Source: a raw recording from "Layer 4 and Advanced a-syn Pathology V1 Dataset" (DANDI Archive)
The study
Alpha-synuclein preformed fibrils, which seed Lewy-like aggregates, were injected into mouse primary visual cortex (V1), and neuronal calcium was imaged there in vivo. The collection was made to follow layer 4 activity 3-6 months after injection and, in another mouse line, activity at an advanced stage of pathology.

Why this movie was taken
It is one of many runs, not chosen for its content. It is a spontaneous activity run in live Scnn1a-Cre:GCaMP8s mouse 1780, 4 months after injection; the file does not say whether this mouse got fibrils or was a control. GCaMP8s, targeted mainly to layer 4 excitatory neurons, brightens when they fire; it does not label aggregates. Left: two-photon fluorescence, fixed contrast. Right: same field, rise above each pixel's 30th percentile in this clip (dF/F, black 0% to white +116%); fine speckle is noise and embossed edges are tissue motion. Imaging was at 10 Hz; 4 raw frames are averaged per movie frame (0.4 s), so faster events are blurred. The clip is a 59.6 s excerpt (raw frames 339-938 of 3005), downsized, smoothed and rigidly aligned (largest shift 1 px). Bleaching is uncorrected; scale is not recorded; the view may be rotated or mirrored.

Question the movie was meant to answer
Which cells in this field change in calcium signal during a spontaneous run, when, and how are any changes distributed across cells and time?

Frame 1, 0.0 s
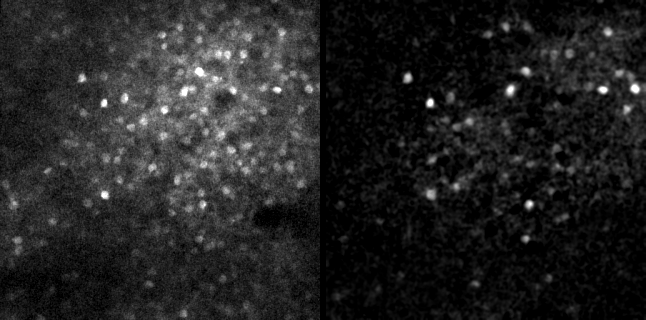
These are mainly layer 4 excitatory neurons of mouse visual cortex, the main cortical targets of visual thalamic input. They also excite one another and are held in check by local inhibitory cells, which this label largely omits. When a neuron fires, calcium enters through voltage-gated channels and binds GCaMP8s. Fluorescence rises quickly and fades more slowly as calcium is cleared, so each signal reports recent firing rather than single spikes. Labelled somata crowd one broad zone and thin out around it, which may reflect uneven expression or a plane cutting obliquely through the layer. The dark gaps within and beside the crowd are probably blood vessels.

In this spontaneous run, thalamic drive, recurrent input and behavioural state can all shape firing. The wider study asks whether synuclein pathology alters such activity, but this animal's treatment is unknown and aggregates are unlabelled.

The population is now sparsely active: roughly a dozen scattered somata stand well above their own baselines, several strongly, while most neurons stay near theirs. Active cells lie among quiet neighbours, and some somata that are bright in raw fluorescence show little rise, so resting brightness is not activity. Weak diffuse signal among cells at one side of the crowd may be neuropil activity or out-of-focus fluorescence. One frame cannot show whether these cells fired together or are decaying from earlier events.

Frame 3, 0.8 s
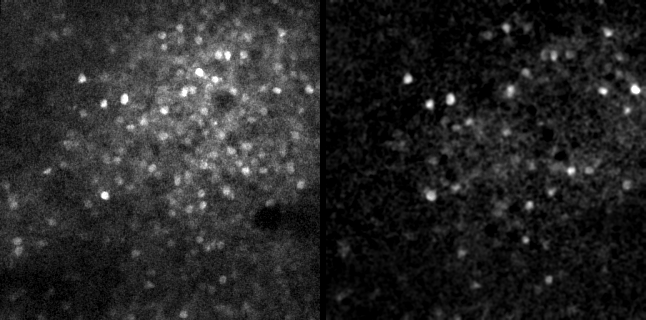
Activity is passing from one subset of layer 4 neurons to another, rather than the whole population rising or falling together. Several cells that were strong at the start, including two near the dark gap inside the crowd and one at its lower edge, lose signal over 0.8 s. They have probably stopped or slowed firing, and their calcium is being cleared. Meanwhile a neuron on the sparse flank climbs from faint to among the strongest, next to a cell that is declining slightly. On the far side of the crowd, another soma and its weaker neighbour rise over the same frames as the flank cell, which could reflect shared input or chance.

A few cells stay high throughout, most clearly one at the edge of the field, suggesting continued firing that replaces the calcium being cleared. So the opening pattern mixes fading, rising and sustained responses. The few risers climb together, so their timing alone does not exclude a common drive, but the simultaneous fading of other cells argues against a population-wide burst. Order within each 0.4 s average is hidden.

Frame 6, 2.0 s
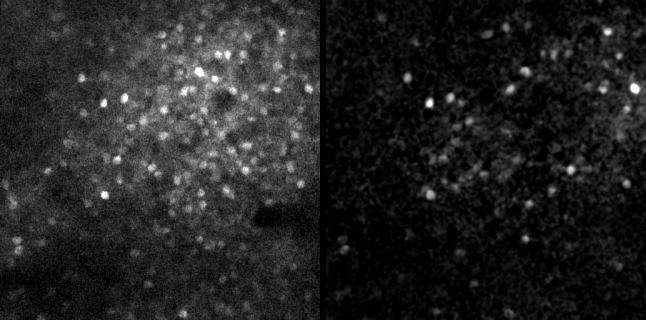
The active set is thinning slowly, and different neurons are following different courses within it. Several somata from the earlier set, including two on the sparse flank and others in the lower crowd, lose signal over the 1.2 s. Their gradual decline fits calcium clearance after firing has slowed. Between those flank cells, a close neighbour stays near the top of the range, as does the cell at the field edge, so proximity does not dictate a shared time course. Continued spiking probably sustains both.

New activity is modest. One neuron above the internal dark gap strengthens by 2.0 s, while a weaker cell beside it appears at 1.2 s and has largely faded by 2.0 s, consistent with a short burst. Near the edge cell, another soma rises at 1.2 s and then weakens. These few, unsynchronised onsets suggest sparse, cell-specific drive rather than a local wave, although the inputs themselves are unseen.

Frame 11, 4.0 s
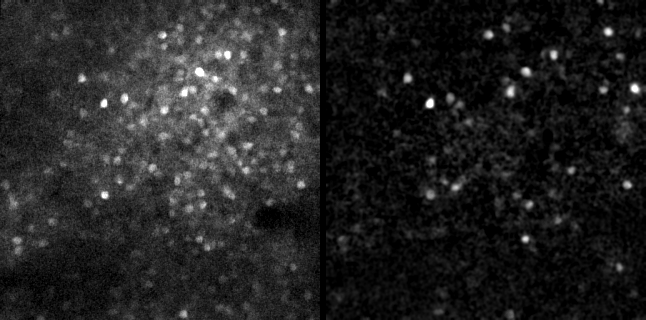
Layer 4 activity stays sparse, but the active set keeps being renewed one cell at a time. Above the internal dark gap, three neighbouring somata were all weakly raised at 2.0 s. Only the middle one climbs, becoming strong by 2.8 s and staying high, while its neighbours remain weak. A neuron beside the gap then brightens at 3.2 s, and another at the upper margin of the crowd strengthens by 3.6 s. Such staggered onsets, with neighbours diverging, suggest that each cell crosses threshold on its own mix of thalamic and recurrent input, though that input is unseen.

Elsewhere, the neuron at the crowd's lower edge strengthens to a peak at 2.8 s and then eases only slightly, while a cell close by rises weakly from 3.2 s. They overlap, and one offset pair is too little evidence for either driving the other. On the lower flank, another neuron holds until 2.8 s and then dims, probably as its firing slows. The field-edge cell and the strongest flank cell remain high, so repeated firing probably continues there.

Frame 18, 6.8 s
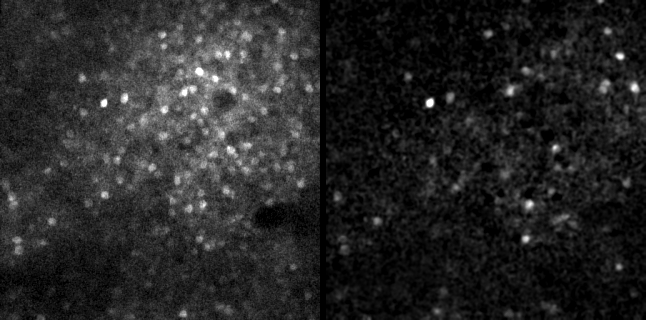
Layer 4 keeps turning over its active cells, with losses gradual and recruitment piecemeal. Above the internal dark gap, the middle neuron that had climbed earlier fades steadily and has lost most of its rise by 6.0 s, and several others on the sparse flank and in the lower crowd sink over the 2.8 s, consistent with firing slowing and calcium being cleared.

New activity arrives at different times. The weak companion of the lower-edge cell jumps by 4.4 s and stays high; the lower-edge cell dims around 6.0 s, then recovers by 6.8 s, so the two overlap rather than hand over. A neuron near the field-edge cell builds to strong by 5.6 s, and one mid-crowd rises abruptly at 6.8 s. The strongest flank cell and field-edge cell persist, probably still firing.

Diffuse signal in the crowd also rises slightly by 6.8 s. This could be neuropil input arriving, but a small focal shift is possible.

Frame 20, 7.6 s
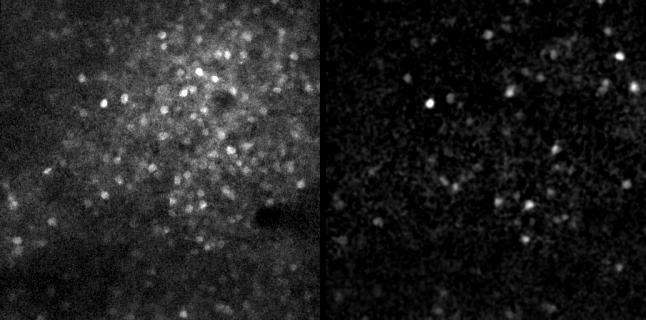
Layer 4 returns to sparse, cell-by-cell firing as the weak diffuse rise seen at 6.8 s subsides by 7.6 s. So brief a rise could be a short volley of neuropil input. However, patchy, distorted signal and dark pits beside somata accompany it, so tissue movement through the focal plane is at least as likely, and it should not be counted as population activity.

One clear recruit stands out: a neuron beside the strong lower-crowd cell is barely raised at 6.8 s, emerges at 7.2 s and is distinct by 7.6 s, while its neighbour stays high. A soma at the crowd's outer side also strengthens modestly. The mid-crowd neuron that rose at 6.8 s holds at 7.2 s, then begins to dim, consistent with a short burst followed by calcium clearance. The close pair near the field-edge cell also fades. The strongest flank cell and field-edge cell remain high, so their firing probably continues independently of the diffuse change.

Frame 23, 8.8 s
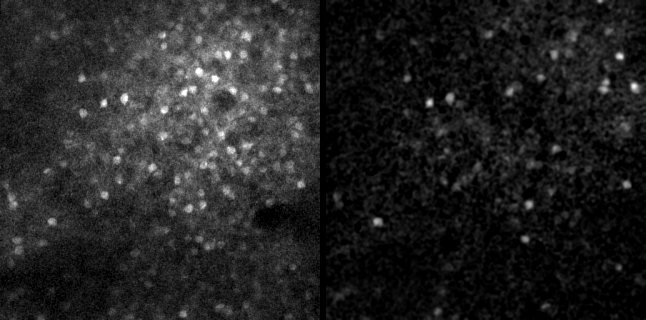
Layer 4 stays sparsely active as some of its persistent cells begin to quiet. The strongest flank neuron holds until 8.4 s and then drops clearly by 8.8 s, so its firing has probably slowed. The soma beside it is brighter at 8.8 s than at 7.6 s, but it wavered in between. The recruit next to the lower-crowd cell weakens at 8.0 s and is almost gone by 8.4 s. That would fit a short burst, although its appearance near the earlier tissue movement makes it less certain. The mid-crowd neuron also keeps fading.

The clearest new activity is a neuron in the sparse tissue well outside the crowd, weak until 8.4 s and strong by 8.8 s. The close pair near the field-edge cell recovers, which could reflect shared input, while the field-edge cell itself remains high. Weak diffuse signal returns across the crowd by 8.8 s, but dark pits beside somata again make motion a likely contributor.

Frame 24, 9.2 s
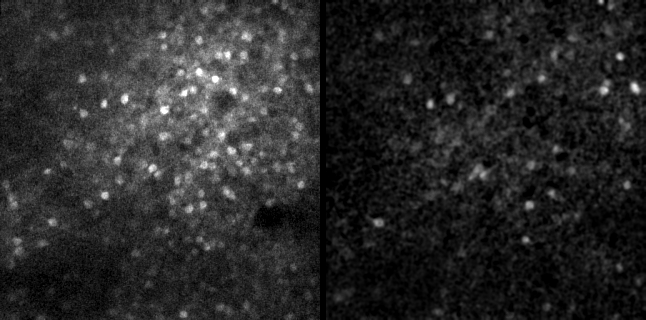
Layer 4 shows a field-wide lift in diffuse signal, the clearest change over this 0.4 s, while individual cells mostly hold or fade. Fluorescence rises across the crowd and in cell-poor tissue at once, by about 4% of the raw mean. A volley of input to the neuropil would do this, but dark pits beside somata and smeared shapes make tissue movement through the focal plane an equally good explanation, so it is not yet evidence for population firing.

On the sparse flank, the formerly strongest neuron keeps dimming, while the soma beside it slips only slightly. The neuron well outside the crowd is also weaker, consistent with a short burst now clearing. The field-edge cell stays high. At the crowd's flank-side lower part, a weakly raised soma strengthens and a second appears against it, both with elongated signal and a thin streak. Two touching neurons may have fired, with calcium also rising in a dendrite lying in the plane, but their smeared outlines share the same doubt about focus.

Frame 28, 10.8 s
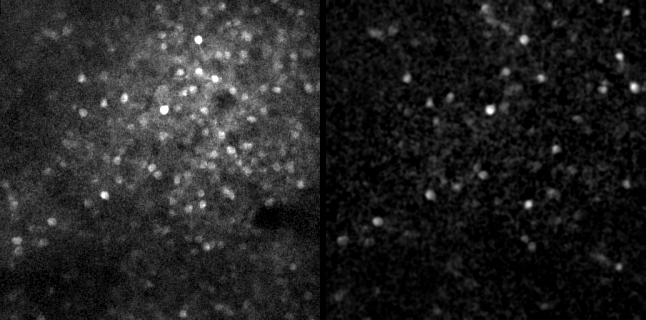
Layer 4 recruits several scattered neurons almost together while diffuse signal is at its highest so far, the nearest thing yet to a coordinated event, though most of the population stays quiet. By 9.6 s, a soma on the crowd's flank side jumps from weakly raised to the top of the range. One near the upper margin, one below the internal gap and one at the lower flank edge also strengthen. Quiet cells lie between them, so a shared volley of thalamic or recurrent input reaching a few responsive neurons is plausible, and the diffuse lift could be its trace in the neuropil. Tissue movement at 9.2 s and chance are not excluded, and order within 0.4 s is hidden.

The first two remain strong at 10.8 s, suggesting continued firing, while the cell below the gap peaks around 10.0 s and declines. Fine processes beside the upper soma probably include its dendrites, with calcium raised by spikes spreading back into them.

An outer-flank neuron follows at 10.4 s, and the outlying cell recovers by 10.8 s. Diffuse signal stays high to 10.4 s and then falls. The touching pair's streak is largely lost and one round soma remains, favouring the focal-shift explanation.

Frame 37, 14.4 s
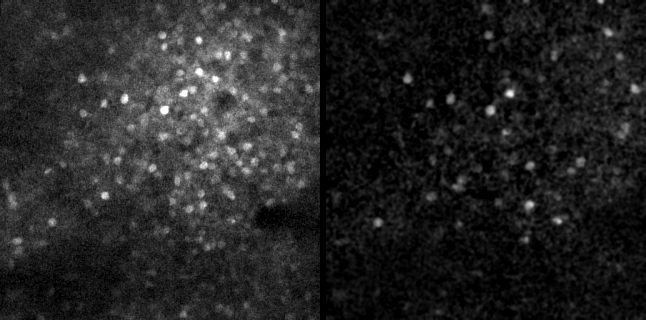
The loosely coordinated recruitment of 9.6 s breaks up, because its members fade at different rates. The upper-margin neuron and the cell below the internal gap are near baseline by 14.4 s, while the flank-side crowd neuron dims only partly, so it probably keeps firing. Whatever input they may have shared at onset, it did not hold them together. The field-edge cell, persistent until now, also weakens, suggesting it fires less.

Layer 4 instead recruits cells one by one. The flank neuron nearest the crowd peaks by 12.0 s and has dropped by 12.8 s, like a short burst, and the farther flank neuron rises separately at 13.2 s and stays up. The lower-crowd cell dips, then surges by 12.8 s, so its firing probably resumed. Beside the gap, a neuron is weakly raised from 12.8 s and becomes strong by 14.4 s, which fits calcium building over repeated spikes.

A faint diffuse rise on the crowd's far side at 14.4 s could be neuropil input or another focal shift.

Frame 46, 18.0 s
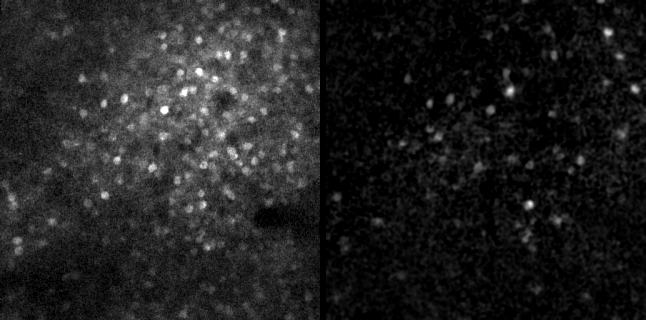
Layer 4 adds single-cell bursts on top of a few sustained neurons, without a population-wide event. On the crowd's far side, a weakly raised neuron reaches the top of the range by 15.2 s, then falls sharply by 15.6 s to a modest level that persists to 18.0 s. A short burst followed by slower firing would explain this. Above the internal gap, another neuron emerges at 15.2 s, peaks at 15.6-16.0 s and fades by 17.6 s, while the active cell beside it and the lower-crowd cell stay raised. Distinct firing histories thus persist even between near neighbours.

Three neurons along the crowd's outer far margin are weak around 16.0 s and stronger together by 16.8 s, the uppermost still strong at 18.0 s. Shared input is possible, but a regional focal shift could also link them. Weak flank-side signals at 18.0 s come with darkened tissue nearby, so they remain doubtful as new firing.

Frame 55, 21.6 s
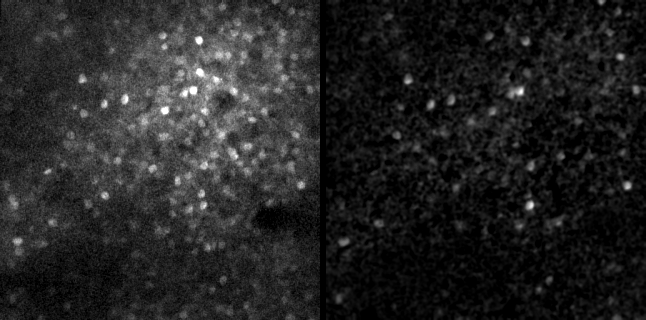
Layer 4 continues as staggered, cell-specific firing, and the three far-margin neurons now part ways. The uppermost and lowest dim from 18.4 s, while the middle one climbs to a peak at 20.0 s and then partly declines. Their separate courses weaken the idea that shared input or one regional focal shift kept them together, though either could still have contributed to their rise.

Beside the internal gap, the strong neuron fades gradually to a modest level by 20.4 s, consistent with slowed firing and calcium clearance. A soma directly against it then becomes bright by 21.6 s, a new recruit whose timing does not show that one drove the other. Above the lower-crowd cell, which itself dips to 21.2 s and recovers, a weakly raised neuron jumps at 20.8 s and has dropped by 21.6 s, like a short burst. An upper-crowd neuron flickers at 20.8 s and rises again at 21.6 s, when one at the crowd's far lower margin and two on the sparse flank also strengthen. The diffuse background is slightly higher than at 18.4 s, too little to call a population event.

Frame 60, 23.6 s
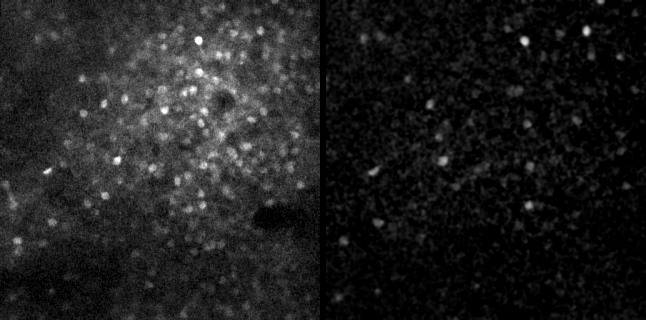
Layer 4 passes through a brief joint upswing and then falls back, with two upper neurons strongest. Between 22.0 and 22.8 s the upper-crowd cell, modest at 21.6 s, reaches a peak and stays strong. The sparse-flank neurons climb to their own peaks together and the lower-crowd cell strengthens, all as diffuse signal rises across the field. Shared drive would explain this, but the image also jitters slightly at 22.0 s, so movement may add to it. A thin process below the upper soma brightens at 22.0-22.4 s and then fades; it is probably a dendrite in which calcium rose as spikes spread back from the soma. A far-side upper neuron jumps at 22.8 s and holds, while a weaker soma below it rises only briefly.

By 23.6 s the flank and lower-crowd cells are falling together and the far lower-margin cell is nearly at baseline, as diffuse signal drops. Firing may have slowed across these cells, but so common a decline could also begin with tissue leaving focus. The touching pair beside the internal gap fades as well.

Towards the flank, a soma and an elongated spot brighten by 23.2 s against that trend. The soma may be firing, but a faint streak in the crowd and nearby darkened tissue make a focal shift a serious alternative for both.

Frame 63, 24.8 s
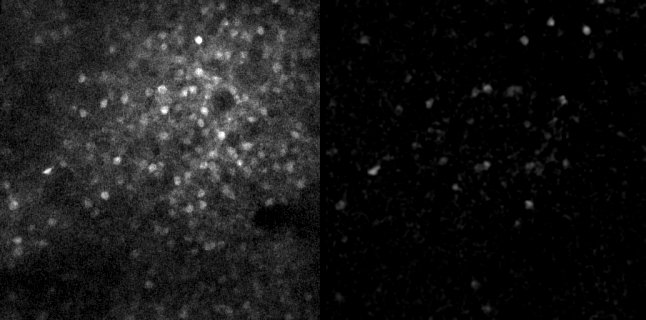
Layer 4 dims almost everywhere at once, more like a change in what the focal plane samples, or in state, than cell-by-cell quieting. Mean fluorescence, already falling since 22.8 s, drops a further 8% by 24.8 s, with losses in the crowd, in cell-poor tissue and even inside the dark vessels. Most active cells sink over the same frames: the upper-crowd, lower-crowd and flank neurons together, and a flank-side neuron at the crowd's lower part, which is near baseline by 24.8 s. A widespread fall in neuropil input could contribute, but the resting pattern of quiet tissue shifts too, so movement of the tissue through focus is probably involved, and the lost signal should not all be read as lost firing.

Against the fall, a few cells switch on. On the flank side of the internal gap, a neuron barely raised at 24.0 s strengthens at 24.4 s with a faint process, possibly a dendrite, and its neighbour follows weakly. A soma between the two upper cells brightens by 24.8 s, and another emerges at the gap's far edge. Real firing is likely in some, but newly focused cells would look similar. Towards the flank, the elongated spot persists while the soma fades, which weakens a single shared cause for their earlier rise.

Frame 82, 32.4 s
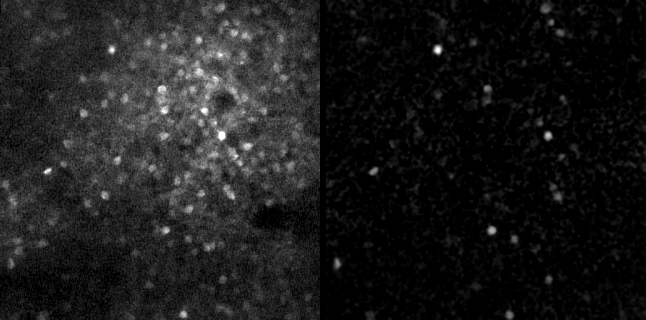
Layer 4, in a field that stays dim after the drop near 24 s, settles onto a few strong, longer-lasting responders that switch on seconds apart. The upper-crowd neuron sinks by 27.2 s, and the far-side upper one follows after a last peak near 26.4 s. A soma just below the internal gap jumps to the top of the range by 28.8 s and dims only partly by 32.4 s, so renewed firing probably sustains it. A neuron below the crowd emerges at 27.2 s and holds. A flank-side upper one builds from weak at 28.8 s to very strong by 31.2 s, consistent with repeated spikes. These separate onsets come seconds after the field-wide drop, so focus alone is unlikely to explain them. The cells that were strong before it mostly stay quiet, however, and some of that loss may be focal.

The pair on the gap's flank side, raised together at 24.8 s, fades and then brightens together again by 30.0 s. One is near baseline by 31.2 s while the other lingers. This recurrence makes shared input more plausible, but does not prove it.

A lower-flank soma that had been quiet rises from 25.2 s and stays high until 28.4 s before falling to baseline. The elongated spot strengthens over the same seconds but eases only partly, so the two share a rise without sharing a course.

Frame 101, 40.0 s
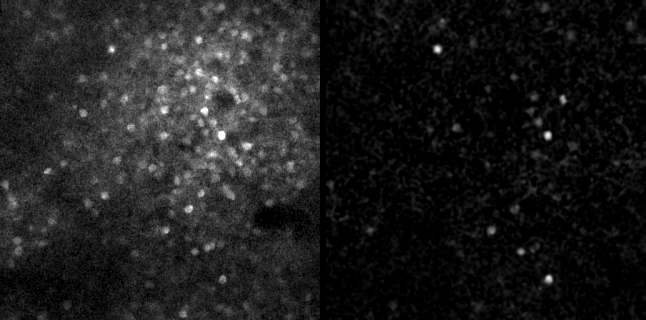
Layer 4 keeps a few long-lasting responders going, but by different routes. The flank-side upper neuron stays near the top of the range through 38.8 s and eases only slightly by 40.0 s, so repeated firing probably keeps replacing cleared calcium. The soma below the internal gap instead sinks to a weak level by 34.8-36.0 s, then surges again by 37.6 s and stays strong, which fits a pause followed by a second bout. Signal dips across the field at 33.6 s, perhaps through focus, but that soma stays low after the background recovers.

New firing remains scattered. A neuron farther below the gap brightens briefly at 36.0 s, whereas an isolated lower cell wavers until 37.6 s before becoming strong by 38.8 s. The far-edge gap cell builds gradually, while several somata between the gap and the resurging cell rise modestly from 34.8-36.0 s. Local recurrent or shared input could raise them, but their unequal courses show no clear joint burst. The cell below the crowd holds through 38.8 s and only then weakens.

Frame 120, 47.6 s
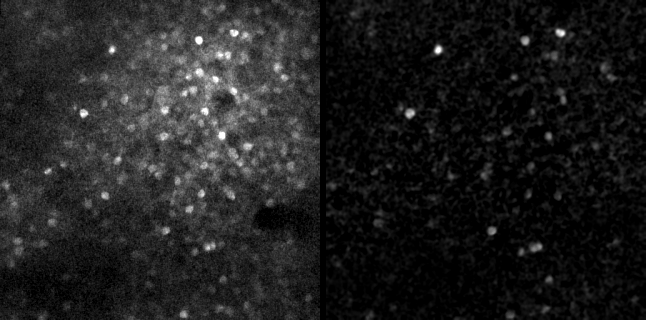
Layer 4 hands its strongest activity from the lower cells to a few upper and flank neurons, again cell by cell. The isolated lower neuron holds until 41.2 s, then sinks to a weak level by 44.0 s, probably as firing slows and calcium clears. The soma below the internal gap dips at 41.2 s, is strong again at 44.0-45.2 s and fades by 47.6 s, extending its pattern of repeated bouts. The modest somata between it and the gap wane too, but unevenly. A far-margin neuron and one against the gap jump together at 40.8 s, as diffuse signal rises briefly, and decay at different rates over the next few seconds, which fits short bursts with a possible shared trigger.

On the sparse flank, one neuron builds from faint to strong by 47.6 s. The upper-crowd cell strengthens from 46.4 s, and a far-side upper one follows at 47.6 s; shared drive could link these late rises, but chance could too. A close pair below the crowd rises together by 46.4 s. The flank-side upper neuron stays strong throughout, so its firing probably continues regardless.

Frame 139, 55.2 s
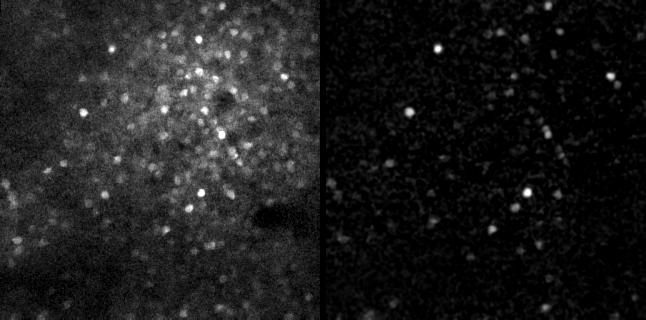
Layer 4 briefly recruits several scattered flank-side neurons around 50.8 s, then returns to staggered firing. A lower-flank neuron, only a faint ring at 50.0 s, reaches the top of the range by 50.8 s and is weak by 54.8 s. The ring fits calcium signal in cytoplasm around an indicator-poor nucleus. A flank-side crowd neuron and two weaker neighbours rise in the same frame but fade faster, and the sparse-flank neuron has surged just before, at 50.4 s. Shared input could explain the grouping, though most cells stay quiet.

The upper-crowd cell strengthens at 51.6 s and one at the upper margin at 52.8 s, around a modest crest in diffuse signal, and both wane by 55.2 s. A lower-crowd neuron, just beside the cell that dominated there early in the clip, builds from 52.8 s and is strong by 53.6 s, and a far-margin pair jumps at 54.8 s. The sparse-flank neuron dips, recovers and peaks near 54.0 s, suggesting repeated bouts, while the flank-side upper cell stays strong.

Below the internal gap, a beaded line runs through a soma from 54.8 s. It is possibly a calcium-filled dendrite, but a focal shift could also expose it.

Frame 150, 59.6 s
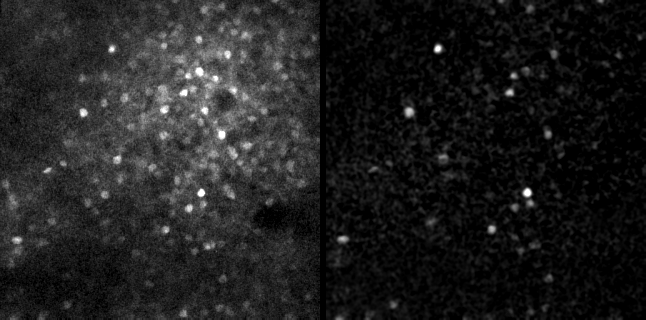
Layer 4 ends the clip as it began, sparsely active, with a few sustained neurons and slow turnover around them. The far-margin pair fades together from 55.2 s to near baseline by 58.0 s, consistent with one brief bout and calcium clearance; shared input remains possible. The lower-crowd neuron dips at 56.0 s but is strong again by 57.6 s, suggesting renewed firing. A close neighbour emerges at 58.8 s; its position matches the lower-crowd cell that was strong early in the clip.

On the internal gap's flank side, two neighbouring somata build together from weak signals, becoming distinct by 58.8 s. They lie closer to the gap than the pair seen around 24.8 and 30 s, so they are different cells; one sits where a neuron beside the gap was strong early in the clip. Shared drive remains possible, but this is not a third recurrence. A lower-flank neuron also strengthens by 59.6 s, separately.

The beaded line largely vanishes by 56.8 s while its soma stays weakly raised, so dendritic calcium clearing faster and a focal shift both remain possible. The flank-side upper cell stays strong; the sparse-flank neuron eases only at the end. No population-wide burst appears.

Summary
Layer 4 excitatory neurons receive thalamic input, excite one another and are restrained by local inhibition. Spiking admits calcium that GCaMP8s reports, so the signal follows recent firing. Throughout this spontaneous run, a few scattered neurons were strongly active among many quiet ones. Turnover was gradual within each part of the clip, but the active set changed abruptly near 23-25 s.

At 0-8.4 s, a sparse-flank neuron and a field-edge cell stayed high while others faded or fired briefly. Several scattered cells switched on almost together by 9.6 s, during the highest diffuse signal of the clip, then decayed at different rates. Sequential recruitment resumed until two upper neurons dominated at 22-24 s. Fluorescence then fell about 14% across the whole field between 22.8 and 24.8 s, including vessels and cell-poor tissue, and recovered only partly. From about 29 s, longer-lasting responders took over: a flank-side upper neuron stayed strong to the end, while the soma below the internal gap fired in repeated bouts. Another loose grouping occurred at 50.8 s. The clip ended with sparse-flank, flank-side upper and lower-crowd neurons strong. Distributed thalamic and recurrent drive under inhibition could produce this pattern, but none of those inputs was imaged.

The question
The movie answers it partly. Scattered somata change mostly one by one, often with quiet neighbours, and their time courses range from bursts of about a second to activity lasting roughly 30 s. Of 34 cells often strong before about 23 s, only two were often strong after 25 s, although 22 recurred across the two halves of the earlier period. This switch coincides with the field-wide drop and a lasting change in the resting image. Tissue movement through focus probably contributed; a change in behavioural state could have accompanied it. Somata change relatively little for shifts of a few microns [PMC7318612], so movement alone may not explain the exchange, but the movie cannot separate the two. The percentile baseline, set largely by the dimmer period, also exaggerates earlier diffuse signal and can understate cells active for most of the clip.

Groupings at 9.6 and 50.8 s are the nearest to coordination, with a weaker joint upswing at 22.0-22.8 s; simultaneous onsets did not clearly exceed chance, and no population-wide burst appears. Timing within 0.4 s, spike counts and causes remain unresolved. With treatment unknown and no comparison group, nothing here can be attributed to synuclein.

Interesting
1. The flank-side upper neuron stays strong from about 31 to 59.6 s. GCaMP8s decays far faster (half-decay about 0.2 s in fly visual neurons [PMC10060165]), and the cell switched on seconds after the field-wide drop, so continued firing is likely (moderately sure); impaired calcium clearance is possible. Targeted electrical recording with imaging, then comparison across fibril and control mice, would test this.

2. The lower-crowd cell strong until about 23 s is weak at 59.6 s, when its close neighbour is strong. Neighbours may receive different inputs or compete through inhibition, but the focal change between the two periods could favour one over the other, and chance is possible (low confidence). Correlations across the full run, against time-shifted traces and with a depth reference, would help.

3. Two neighbours on the gap's flank side rise together around 24.8 and 30 s, but their traces correlate only moderately over the clip (about 0.4), and the pair rising at 58.8 s consists of different cells. Shared input is possible (low confidence). Tracking registered cells at full rate, with a second plane to check focus and thalamic axon imaging, would test it.

